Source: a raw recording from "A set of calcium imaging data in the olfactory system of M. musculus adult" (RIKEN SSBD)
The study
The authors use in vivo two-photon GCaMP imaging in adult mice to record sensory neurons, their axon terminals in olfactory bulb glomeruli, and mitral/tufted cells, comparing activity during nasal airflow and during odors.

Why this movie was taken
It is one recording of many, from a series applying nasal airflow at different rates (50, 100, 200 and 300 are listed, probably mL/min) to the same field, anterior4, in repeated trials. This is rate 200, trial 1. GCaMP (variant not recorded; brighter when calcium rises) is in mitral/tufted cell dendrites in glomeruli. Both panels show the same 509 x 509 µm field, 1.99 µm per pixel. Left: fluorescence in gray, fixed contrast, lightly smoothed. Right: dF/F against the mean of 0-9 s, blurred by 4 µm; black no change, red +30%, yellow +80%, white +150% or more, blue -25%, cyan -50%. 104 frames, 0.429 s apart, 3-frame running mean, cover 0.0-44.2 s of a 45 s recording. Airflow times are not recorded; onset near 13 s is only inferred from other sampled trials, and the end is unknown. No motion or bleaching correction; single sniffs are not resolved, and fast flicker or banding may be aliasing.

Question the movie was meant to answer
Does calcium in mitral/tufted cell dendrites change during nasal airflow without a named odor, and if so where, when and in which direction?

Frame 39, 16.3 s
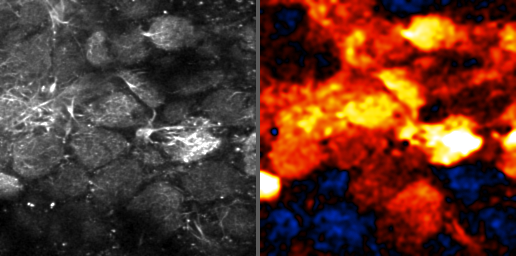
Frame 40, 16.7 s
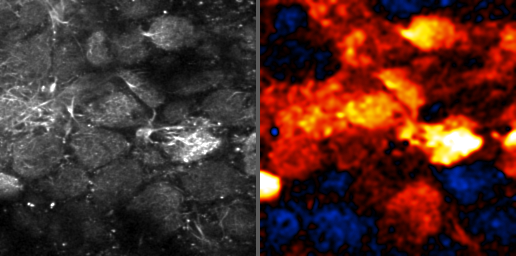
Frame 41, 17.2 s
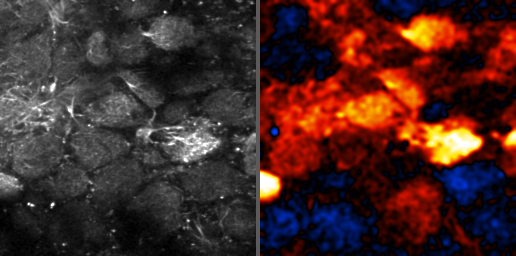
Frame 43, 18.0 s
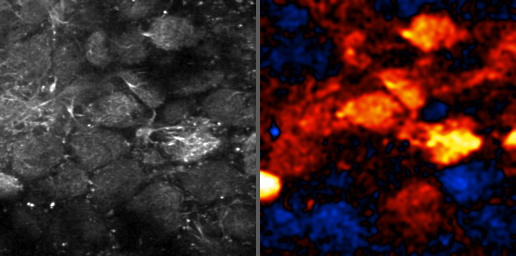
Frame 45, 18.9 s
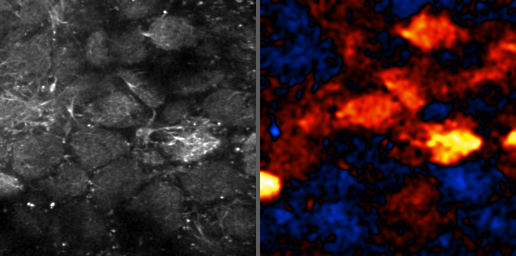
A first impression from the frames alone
One glomerulus is suppressed during the broad response, then overshoots at the shared fall (OFF-type response). Seen: calcium in the corner tufts dips at 14.6 s, while most of the field is still at peak. It stays near -9% until about 24 s, returns to its mean by 24.5 s as the excited glomeruli fall together, and is about +10% by 25.3 s and +17% by 27 s. The rise stops at the glomerular border. The neighbour, also suppressed, rises more slowly (from 25.7 s to about +10% at 29-30 s), so two offset kinetics sit side by side. According to the notes, the corner does this in every trial checked, including low rates where excitation had mostly decayed, so its suppression seems to follow the airflow period rather than neighbours' activity. Inference: airflow may lower tonic sensory release in this receptor channel, or hold it under sustained long-range inhibition, with rebound on release. The GCaMP signal cannot separate these.

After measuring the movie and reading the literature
One glomerulus falls during airflow, overshoots after
When air was blown through a mouse's nose, one small relay station of its smell centre dimmed while most others lit up, then brightened past its starting level about 10 seconds later, in all six recordings of the same spot, though clearly beyond its surroundings in only four.

First, what could not be tested: there are no valve times, no blanks, no varied flow duration, no odor-free-air control, and no measure of z-focus or blood vessels. So airflow offset at about 24 s, and every mechanism, is inferred.

What is seen: nasal airflow excites most mitral/tufted glomeruli in this field, but the one in the lower-left corner does the reverse. It drops below -5% at 14.6 s, averages -0.21 until about 23.5 s, and, as sustained excitation collapses (half-fall 24.5 s), climbs to +0.35 at 27 s and decays over more than 10 s. The change stops at the glomerular border; its step of +0.42 compares with at most 0.09 in quiet windows. In-plane drift is at most 0.35 px. The 3-frame mean shifts onsets by about a frame and low baseline inflates percentages, but neither makes a dip and overshoot.

The dip and step occur in 6 of 6 movies, in one glomerulus of one field; of 420 tiles only eight, all here, do both in every movie. At 50 and 100, in 3 of 3 movies, the main excited glomerulus is already near baseline, yet the corner stays down and still steps up. That argues against a mirror of overall excitation, but the glomerulus just above stays active (+0.37 to +0.99).

Against the reading: the mean overshoot is weak in 100_1 (+0.06) and absent in 50_4 (-0.03). Against four reference regions the rebound is clearly local in 4 of 6 movies; in the same two it fails one reference, and their dip is nearly shared with the gap. These two may be at another focal plane. The rise begins earlier at 50-100 (22.7-23.2 s) than at 200-300 (24.0-24.9 s), which weakens strict locking to offset.

The first reading needs two corrections. The neighbour rises first, then dips and rebounds only at 200-300 (3 of 6 movies). Its recovery starts with the corner's and is slower, not later.

Mechanism is open: suppressed M/T calcium usually comes with suppressed glutamate during odor (PMC8059884), while juxtaglomerular work places OFF and inhibited responses in the glomerular network (PMC3578271).

The nearest opened paper, PMC13066794, already reports odor-suppressed mouse M/T glomeruli that rebound; honey-bee glomeruli are inhibited by clean air (PMC8691435). What is left is the same pattern under airflow without a named odor. The likely source (Iwata et al. 2017) could not be opened and may plot it. I judge this a real new case of a known kind.

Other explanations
1. Motion or focus. Against: in-plane drift at most 0.35 px, similar in dip and rebound; border-limited; same sign 6 of 6. For: z-shift not measured, and two low-rate movies may lie at another plane. About 5%.

2. Scatter or neuropil. Against: neighbours rise at 14 s while the corner does not (corner minus gap about -3 to -4 gray levels, 6 of 6); rebound survives all references in 4 of 6. For: rebound fails one reference in 100_1 and 50_4, and their dip is nearly shared with the gap (-0.2, -0.1). About 3% at 200-300 and 100_4; about 20% for those two movies.

3. Haemodynamic absorption. Against: dip within about 1-2 s of onset, steep reversal, glomerular outline. Vessel signal not measured. About 5%.

4. Inhibition that follows a few sustained excited glomeruli, and not airflow itself. For: one adjacent glomerulus still active at 50-100; later, longer rebound at 300. Against: the visible main excitation is gone in 3 of 3 low-rate movies while the corner stays down. About 35%.

5. Trace odor in the delivered air, or loss of room-air odor, in place of a mechanical cue. No control. About 30%.

6. Intrinsic recovery about 10 s after onset, not linked to offset. For: duration apparently never varies, and the rise starts earlier at 50-100. Against: coincides with the shared fall at 200-300. About 15%.

Rivals 4 and 5 overlap with the best explanation (they concern cause, not the response).

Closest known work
Nearest: PMC13066794 (passages opened): awake mouse M/T glomerular dendrites, GCaMP6f. Odor ON and OFF population responses are anticorrelated, and the discussion names rebound excitation of glomeruli after suppression during odor. Same: compartment, dip then rebound, seconds-long aftereffect. Differs: odors in a constant airstream, awake. Left as new: the same pattern with nasal airflow and no named odor, in one glomerulus.

PMC3578271 (passages opened): juxtaglomerular OFF cells follow offset when odor duration varies; 4 of 7 inhibited cells rebound; inhibited glomeruli exist. Differs: odors, interneurons.

PMC8059884 (passages opened): suppressed M/T calcium nearly always comes with suppressed glutamate; inhalation can lower ongoing glutamate, attributed to clean air. No airflow-offset rebound in the passages read.

PMC3027679 (passages opened): rat, deodorized nasal airflow, 12 of 45 mitral cells air-sensitive. No OFF rebound in the passages read.

PMC8691435 (passages opened): honey bee, clean air excites some glomeruli and inhibits others, inhibition not scaling with flux. No post-air rebound in the passages read.

PMC11908152 (passages opened): M/T glomeruli suppressed by odor, suppression scaling with excitation. PMC4219419 (passages opened): nothing on airflow OFF responses in the passages read.

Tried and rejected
In-plane motion (registration of whole field and lower left): too small. Bright specks as controls: the corner's pattern did not appear in well-matched ones; poor matches in 100_1 and 50_4 limit this. Reference subtraction: rebound positive with all four references in 4 of 6, dip negative with all four in 5 of 6. Tile search: only the corner qualifies in all six.

Display and averaging: the 3-frame running mean can shift onsets by about one frame and soften steps, but cannot make a 10 s dip or an overshoot. dF/F on a low baseline inflates percentages, and black clipping would shrink the dip; gray-level traces keep the signs. ROI size does not matter. The file is a processed movie, so raw detector values were not tested.

Rejected: dose dependence of overshoot (two rate-100 trials gave +0.06 and +0.51); neighbour as a reliable second OFF glomerulus (3 of 6); a later recovery onset in the neighbour. Not measurable: z-focus, vessels, blanks, valve times.

